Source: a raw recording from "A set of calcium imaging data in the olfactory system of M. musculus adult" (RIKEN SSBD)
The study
In vivo two-photon GCaMP imaging of sensory neuron cell bodies, their axon terminals in glomeruli, and mitral/tufted cells, comparing activity during nasal airflow (natural breathing, artificial sniffing or continuous flow) and during odors at several dilutions.

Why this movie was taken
It is one of many odor trials, not chosen for what it shows. Tracheotomized living mouse, olfactory bulb, GCaMP3 in mitral/tufted cells (dendrites in glomeruli, inferred; nothing is labelled in the frames). Odor: guaiacol 1:1000 (inferred from the file label), 12 s exposure, onset inferred at about 55 s, so offset near 67 s; no stimulus trace exists. Artificial sniffing, one cycle per 0.6 s (inferred). Both panels show the same 414 x 24 µm strip, 0.66 µm per pixel, enlarged 3x. Top: gray fluorescence, fixed contrast. Bottom: blurred dF/F against 48-53 s; black no change, red +30%, yellow +80%, white +150% or more, blue -25%, cyan -50%. Frames are 0.109 s apart, each the mean of 3 scans, covering 48.0-75.8 s of an 81 s recording. Detector offset is not subtracted; no motion or bleaching correction.

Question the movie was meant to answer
Does fluorescence along the strip change around the odor exposure or with the sniff cycle, and if so where, when and in which direction?

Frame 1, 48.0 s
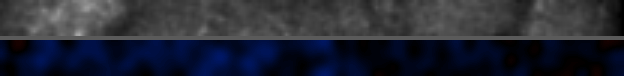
Mitral and tufted cells, the output neurons of the olfactory bulb, are probably being imaged here through their apical dendritic tufts inside glomeruli. Each glomerulus gathers axons from sensory neurons expressing one odorant receptor; those axons release glutamate onto the tufts, while periglomerular and short-axon interneurons restrain both sides. Depolarization and spikes bring calcium into the dendrites, and GCaMP3 brightens, with a decay of several hundred milliseconds that should blunt but may not erase a 0.6 s sniff rhythm. Airflow alone can drive this pathway, partly because many olfactory sensory neurons are mechanosensitive, so guaiacol will arrive on top of an already paced circuit and may excite some glomeruli and suppress others.

No odor is expected yet. The strip holds diffuse, resting neuropil fluorescence, strongest in a patch near one end and broken by darker gaps, probably borders between the several glomeruli that 414 µm could span. Resting brightness reflects indicator and dendrite density as well as calcium, so the bright patch need not be more active. Much of the half containing it sits slightly below its own 48–53 s average, while the other half is nearly neutral. That fits a low phase of sniff-driven calcium, but noise or slight tissue motion could do the same; one frame cannot decide.

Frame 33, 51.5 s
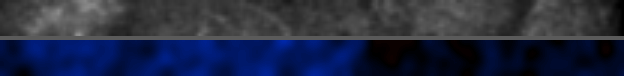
Before odor, mitral/tufted dendrites in just over half the strip, including the bright patch, follow the sniff rhythm. Their GCaMP3 signal rises and falls about every 0.6 s, six times by 51.5 s, swinging about 10% either side of the 48–53 s mean in the bright patch and 5–8% in its neighbours. Each airflow pulse probably makes receptor neurons release glutamate onto these tufts. In other work, odorless airflow entrains sensory neurons at least partly through mechanosensation, and imaged tufted cells lock to it more often than mitral cells (PMC7378796), so tufted dendrites may contribute much of this beat.

The 51.5 s frame catches one trough, about 9% below the mean, and no lasting inhibition is developing. The beat ends abruptly at a dim gap, probably a glomerular border. Beyond it, dendrites vary by only 1–2%, as expected if their receptor neurons are much less sensitive to airflow. Landmarks hold still and the whole responding group swings together, which argues against sideways motion, although slight focus movement with each sniff is not excluded.

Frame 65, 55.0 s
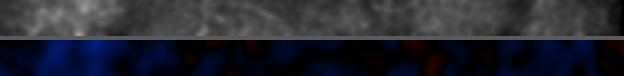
Mitral/tufted dendrites keep beating with the sniff as before, and no guaiacol response is visible by 55.0 s. That is only the inferred onset, and odor must still be drawn in, cross the mucus and drive receptor transduction before glutamate reaches the tufts.

Six more cycles pass in the larger group, with peaks near 51.8, 52.4, 53.0, 53.6, 54.2 and 54.8 s and troughs about 0.3 s between them. The alternating low and recovered signal is therefore one regular rhythm, as expected from paced airflow, and neither a fading baseline response nor irregular circuit activity. The 55.0 s frame falls near a trough.

The resting-bright patch has the deepest swing, so it is probably a separate glomerulus with stronger airflow drive. Its mean also drifts down by about 5% over the seven seconds and its neighbours' by about half that, through waning drive, slight bleaching or slow focus drift. The far half neither drifts nor beats clearly.

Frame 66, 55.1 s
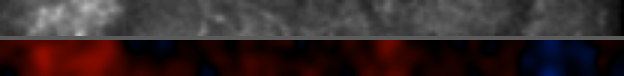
Mitral/tufted dendrites in the resting-bright patch begin an upstroke larger than any earlier sniff beat. Their GCaMP3 signal jumps in one 0.11 s step from about 6% below the 48–53 s mean to about 13% above it, where ordinary upstrokes gained at most 12 points per step. The rise fills a patch about 55 µm wide, plausible for one glomerulus, and falls off sharply at its border, so noise is unlikely.

An ordinary upstroke was due at about this time, so extra glutamate is probably being added to an expected airflow burst. The first guaiacol-laden air could supply it if odor arrived slightly before the inferred onset; a single stronger airflow pulse could also, and one frame cannot decide.

Most remaining dendrites brighten by only about 2%. A small hotspot beside a dim gap rises by about 8%, well beyond its usual 1–2% flicker, so dendrites there may be responding too. A patch toward the far end stays about 3% below its mean, close to its ordinary flicker, so it gives no good evidence of inhibition.

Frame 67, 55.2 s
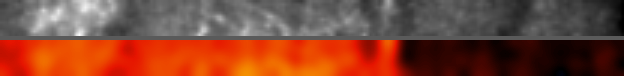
Mitral/tufted dendrites across nearly two-thirds of the strip, about 265 µm, are now strongly excited together. Their GCaMP3 signal climbs within one 0.11 s step to roughly 40–45% above the 48–53 s mean, from near it in the middle tufts and about 13% in the resting-bright patch, with thin dendrite-like strands standing out. The resting-bright patch started first and keeps rising, so the previous burst was the leading edge of a wider event, and the small hotspot beside the dim gap belongs to it.

The response stops sharply at that gap. Beyond it dendrites are only about 3–6% above their mean. That limit argues against a global focus or brightness change and fits glomeruli receiving different receptor neurons; several probably respond together, with slightly different latencies.

Airflow alone is now an unlikely cause: the signal is about four times the highest ordinary sniff peak and is still rising, where earlier beats never exceeded about 11%. Guaiacol carried in on this sniff is the best explanation, which would put its arrival at or slightly before the inferred onset.

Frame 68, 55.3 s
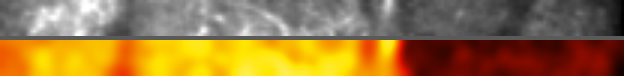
Mitral/tufted dendrites across the responding two-thirds are still accumulating calcium: their GCaMP3 signal climbs from about 40–45% to 65–80% above the 48–53 s mean in one 0.11 s step. The resting-bright patch, which led, now trails the middle tufts in relative terms, at about 70% against 77%, so these probable glomeruli differ in gain as well as latency. Darker gaps rise less, as expected if they hold fewer responding dendrites.

Dendrites beyond the sharp border now brighten too, by about 10–15%, more than they did at any moment before odor, so that region is a late and so far weak responder. The rise is fairly even along it apart from a narrow rim beside the border. Weak or delayed receptor input is likely, but diffuse out-of-focus light from the active neighbours could supply part of it.

Several times larger than any earlier sniff beat, the rise in the early group is best explained by guaiacol riding on this sniff.

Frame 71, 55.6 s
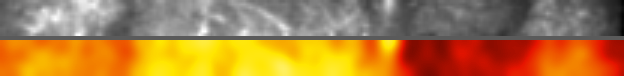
Mitral/tufted dendrites in the probable glomeruli now fall out of step. The early group peaks near 55.4 s, at about 84% above the 48–53 s mean in the resting-bright patch and 96% in the middle tufts, then dims. That peak falls where the pre-odor rhythm would have put it, so guaiacol is amplifying a beat that airflow already paced. The resting-bright patch, first to rise, falls furthest, to about 60% by 55.6 s, so its glutamate burst has probably ended and calcium clearance, perhaps helped by periglomerular inhibition, now dominates. The middle tufts hold their signal better, near 80%.

Meanwhile a patch about 45–50 µm wide near the far end climbs steadily from about 13% to 48%, still rising as the others fall. Opposite directions at one moment argue against a shared focus or brightness change. This patch crossed 12% about 0.2 s after the resting-bright patch and rises more slowly, as weaker or later receptor input, or inhibition that is slow to relax, could explain. The stretch between it and the sharp border is weaker still, near 20%.

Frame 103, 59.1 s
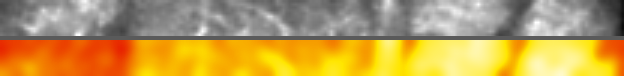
Guaiacol now drives the mitral/tufted tufts on every sniff, and the early and late glomeruli take turns. The early group peaks again at 56.0 s, its largest response, at about 97% above the 48–53 s mean in the resting-bright patch and 120% in the middle tufts. It then beats about every 0.6 s while weakening: by 59 s the resting-bright patch swings between about 32% and 65%, and the middle tufts between about 50% and 85%. Receptor adaptation or presynaptic inhibition of sensory terminals probably sets in within a few sniffs.

The late glomeruli build up in steps. The stretch past the sharp border, about 60 µm wide, climbs from 21% at 55.6 s to 77% at 56.3 s and about 115% by 57.5 s; the far patch reaches 125% by 56.8 s and starts to ease after 58 s. Once up, both crest as the early group dips, close to half a sniff later. Such slow recruitment over repeated inhalations is already seen in the glutamate reaching mitral/tufted dendrites in other work (PMC8059884), so growing sensory or tufted-cell drive is a good candidate; waning inhibition is another. A dark gap separates the two patches throughout, supporting distinct glomeruli.

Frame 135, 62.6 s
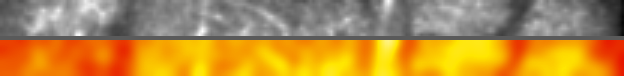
Mitral/tufted dendrites in every glomerulus lose excitation while guaiacol should still be present, since the inferred offset is about 67 s. Averaged over whole sniffs, the far patch falls fastest, from about 105% above the 48–53 s mean to 75%. The stretch past the sharp border slips from about 100–105% to 85–90%, the middle tufts from about 70% to 54%, the resting-bright patch from 50% to 39%, and the thin strand just inside the border from about 90% to 78%. Continued odor accumulation can no longer dominate anywhere. Receptor adaptation or presynaptic inhibition by periglomerular cells probably does; in other work bulb output can also adapt more than its sensory input (PMC8474650). Unequal rates argue against uniform bleaching as the sole cause, though some could add in.

The sniff beat continues through the decline: the resting-bright patch still swings by 30–35 points and the late pair by 15–25. The two groups stay opposed, so early dips such as 60.4 s coincide with late crests. That alternation argues against one strip-wide brightness or focus change, and fits later receptor input or rhythmic inhibition between glomeruli.

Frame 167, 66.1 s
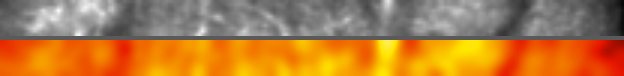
The far glomerulus keeps losing mitral/tufted excitation while guaiacol is probably still present, so its decline should be adaptation or inhibition rather than odor washout. Averaged over whole sniffs, its GCaMP3 signal falls steadily from about 73% above the 48–53 s mean to 50% by 66.1 s, without levelling off. The outer margin fades with it, from about 43% to 30%.

The other glomeruli have slowed or nearly stopped adapting. The late one across the dark gap eases only from about 85% to 76–78%, although both late glomeruli had peaked at similar relative levels, so response size alone does not explain the difference. Receptor-specific desensitization or local presynaptic inhibition probably does. The resting-bright patch holds a mean near 37–38%, while the middle tufts slip from about 54% to 47% and the strand from 78% to 70%. Such unequal slopes make bleaching or strip-wide defocus a poor single explanation.

Every glomerulus still beats with the sniff, the late pair opposite to the early group. At 64.7 s the early tufts sit in a trough, near 20–30%, as the late glomerulus crests near 97%.

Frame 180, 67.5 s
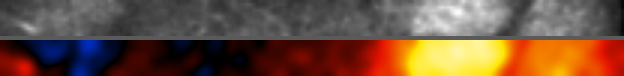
The early glomeruli lose their odor drive abruptly. Their tufts complete one more sniff beat, peaking near 66.7 s at about 54% above the 48–53 s mean in the resting-bright patch and 63% in the middle tufts. They then fall through the next beat, due near 67.35 s, to slightly below the mean and about 6% above it by 67.5 s. With inferred offset near 67 s, guaiacol-driven glutamate has probably stopped. The resting-bright patch undershoots by about 5% on average and 10–15% in places, while a small spot on its outer edge holds near 25%, so individual dendrites or a neighbouring unit outlast it. The strand fades more slowly, to about 36%.

The late glomerulus past the sharp border runs opposite: from about 62% at 66.6 s it climbs through the early group's collapse to about 105–110%, back near its early peak. Release from lateral inhibition that the early glomeruli had been driving, delayed receptor input or an off-response could explain this. The far patch rises too, but only from about 36% to 53%. These opposite swings argue against a strip-wide focus change.

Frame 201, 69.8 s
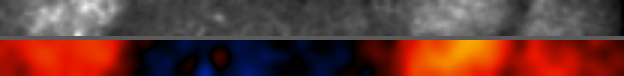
The odor response now unwinds at a different pace in each probable glomerulus. Mitral/tufted tufts in the late glomerulus crest near 105% above the 48–53 s mean at 67.6 s, hold around 85–92% until 68.4 s, then decline in ripples to about 46% by 69.8 s. The far patch swings downward from about 60% to 22%. So long a tail exceeds GCaMP3 decay alone, so residual guaiacol or persistent mitral/tufted firing probably sustains them.

The middle tufts slide from about 6% above their mean to 5–8% below it and lose most of their beat until about 69 s. Airflow has not stopped, because the resting-bright patch regains its rhythm sniff by sniff: crests of about 3%, 21%, 29% and 32% come at 68.0, 68.6, 69.2 and 69.8 s, with troughs rising from about 11% below the mean to just above it. Receptor adaptation or post-odor inhibition that lifts sooner in this glomerulus fits this better than a pause in airflow.

The lit spot on the patch's outer edge fades by 68.4 s as the patch's usual fine texture returns. The changing pattern therefore reflects which dendrites are active, with no need for a tissue shift.

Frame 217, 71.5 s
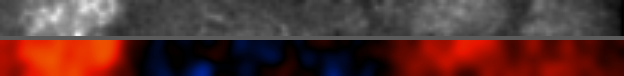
Airflow-paced excitation is strong and regular in the resting-bright patch, and larger than before odor. Its mitral/tufted signal alternates between about 32–37% above the 48–53 s mean (69.8, 70.4, 71.0 and 71.5 s) and 2–6% (70.1, 70.7 and 71.3 s), repeating every 0.6 s, as sniff-driven glutamate should. The swing of about 30 points is nearly twice the pre-odor one, so this glomerulus has become more responsive to each sniff. Lingering guaiacol, reduced inhibition or greater excitability could be responsible.

The middle tufts swing in the same phase but weakly, from about 10% below their mean to 1–5% below it, a smaller beat than before odor. With the rhythm enhanced next door, glomerulus-specific inhibition or receptor adaptation explains their low level better than weaker airflow.

The far patch beats in the opposite phase by about 10 points. It showed almost no beat before odor, so residual odor is more likely than plain airflow to drive it, arriving later in the sniff; lateral inhibition could also contribute. The late glomerulus decays from about 46% to 20% with only a faint ripple, so its guaiacol drive is probably fading.

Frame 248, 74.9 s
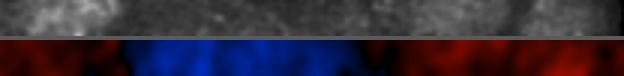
Sniff-paced excitation continues steadily in the resting-bright patch. Its mitral/tufted signal crests at about 36–40% above the 48–53 s mean near 72.2, 72.7, 73.4, 73.9 and 74.6 s and falls to 4–7% between, reaching one such trough at 74.9 s. Neither crest nor trough changes much over more than three seconds, so the enhanced response to airflow is a lasting state and not a brief rebound at odor offset.

The middle tufts keep the same beat but small, moving between about 2–5% and 9–11% below their mean, so any post-odor inhibition or adaptation has neither clearly lifted nor deepened.

The late glomerulus drifts from about 20% to 8–10%, as expected if its guaiacol drive is running out. The far patch falls from roughly 14–24% to 7–11%, and its opposite beat shrinks along with its mean. That pairing supports residual odor as the source of the late beat, since plain airflow still drives the resting-bright patch undiminished.

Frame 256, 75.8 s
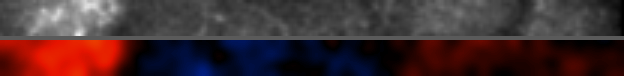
Sniff-paced excitation persists in the resting-bright patch. Its mitral/tufted signal climbs from about 5% above the 48–53 s mean to 34% at 75.1 s, drops to about 3% by 75.5 s and regains about 30% by 75.8 s, matching the 0.6 s cycle. Glutamate arriving with each airflow pulse probably drives this. The fall takes about 0.3 s, which GCaMP3 can follow if its decay constant is near the reported 150 ms (PMC4429559), so tissue movement is not needed to explain it.

The middle tufts keep the same beat but stay about 3–11% below their mean throughout, so their low level outlasts the inferred odor offset by over 8 s. Inhibition or adaptation could explain it. Strip-wide bleaching is less likely, because the strand beside them has returned to its mean, though local drift is possible. The late glomerulus ripples oppositely, near 15% at 75.5 s and 6% by 75.8 s, and the far patch does so more weakly. Both remain slightly above their mean, perhaps from residual odor drive.

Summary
Olfactory sensory neurons excite mitral/tufted tufts inside glomeruli, local interneurons restrain both, and GCaMP3 reports the resulting calcium. The strip probably crosses several glomeruli. Before odor (48.0–55.0 s) the early group beat with the sniff, about ±8% in the resting-bright patch and ±6% in the middle tufts, while dendrites beyond a sharp border barely moved. At 55.1 s the resting-bright patch rose first; by 55.2 s nearly two-thirds of the strip was excited, peaking at 56.0 s at about 97% in the patch and 120% in the middle tufts. Two glomeruli beyond the border followed, crossing 12% about 0.2 s later, and reached 115–125% by 56.8–58.0 s. All then declined at different rates while beating with the sniff, the late pair opposite to the early group. From about 67.0 s the early group collapsed while the late glomerulus rebounded from about 62% to 105%, then decayed. From 68.6 s the resting-bright patch beat again, soon nearly twice as strongly as before odor, while the middle tufts beat weakly below their mean.

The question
Yes on both counts. Fluorescence rises along the whole strip around the inferred exposure: early group first (55.1–55.2 s), late pair slower and longer, with decay after about 67 s and the middle tufts ending about 7% below their mean. It also follows the sniff cycle at 1.67 Hz before, during and after odor in the early group, and during and after odor in the late pair, which crest about 0.28–0.29 s later, close to half a cycle. Three repeat trials of the same label show the same onset order, opposed phases, offset rebound and altered later beat. Without stimulus or airflow traces or a blank trial, I still cannot assign the response firmly to guaiacol. Sideways movement locked to the sniff is only a fraction of a micrometre, too small to explain the rhythm, but focus movement is not excluded.

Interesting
1. The late glomeruli barely beat before odor, yet beat opposite to the early group during and after it, and the late one rebounds when the early group collapses. Delayed receptor input could explain the phase; lateral inhibition could explain both. I am confident of the phase and rebound, less of the cause. Changing sniff frequency would test it, since a fixed delay shifts phase predictably; imaging sensory terminals would show whether either is inherited.

2. After odor, neighbouring early glomeruli diverge: the resting-bright patch beats nearly twice as strongly as before, while the middle tufts beat about 40% less and stay below their mean for over 8 s. This could be glomerulus-specific excitability, inhibition or adaptation. I am fairly sure, because it recurs in the repeats, including two in which the middle tufts show no downward drift before odor, and the strand returns to its mean. Blank trials and local GABA receptor block would help.

3. The far glomerulus declines to about 50% by 66 s although its neighbour, similar at peak, holds near 76–78%. Receptor desensitization, presynaptic inhibition or adaptation within the bulb could differ between them; elsewhere, glutamate reaching mitral/tufted dendrites already shows adapting and facilitating patterns (PMC8059884). Confidence in the difference is good in this trial, since whole-sniff averages show it. Sensory-terminal imaging before and after GABA-B block would separate the causes.

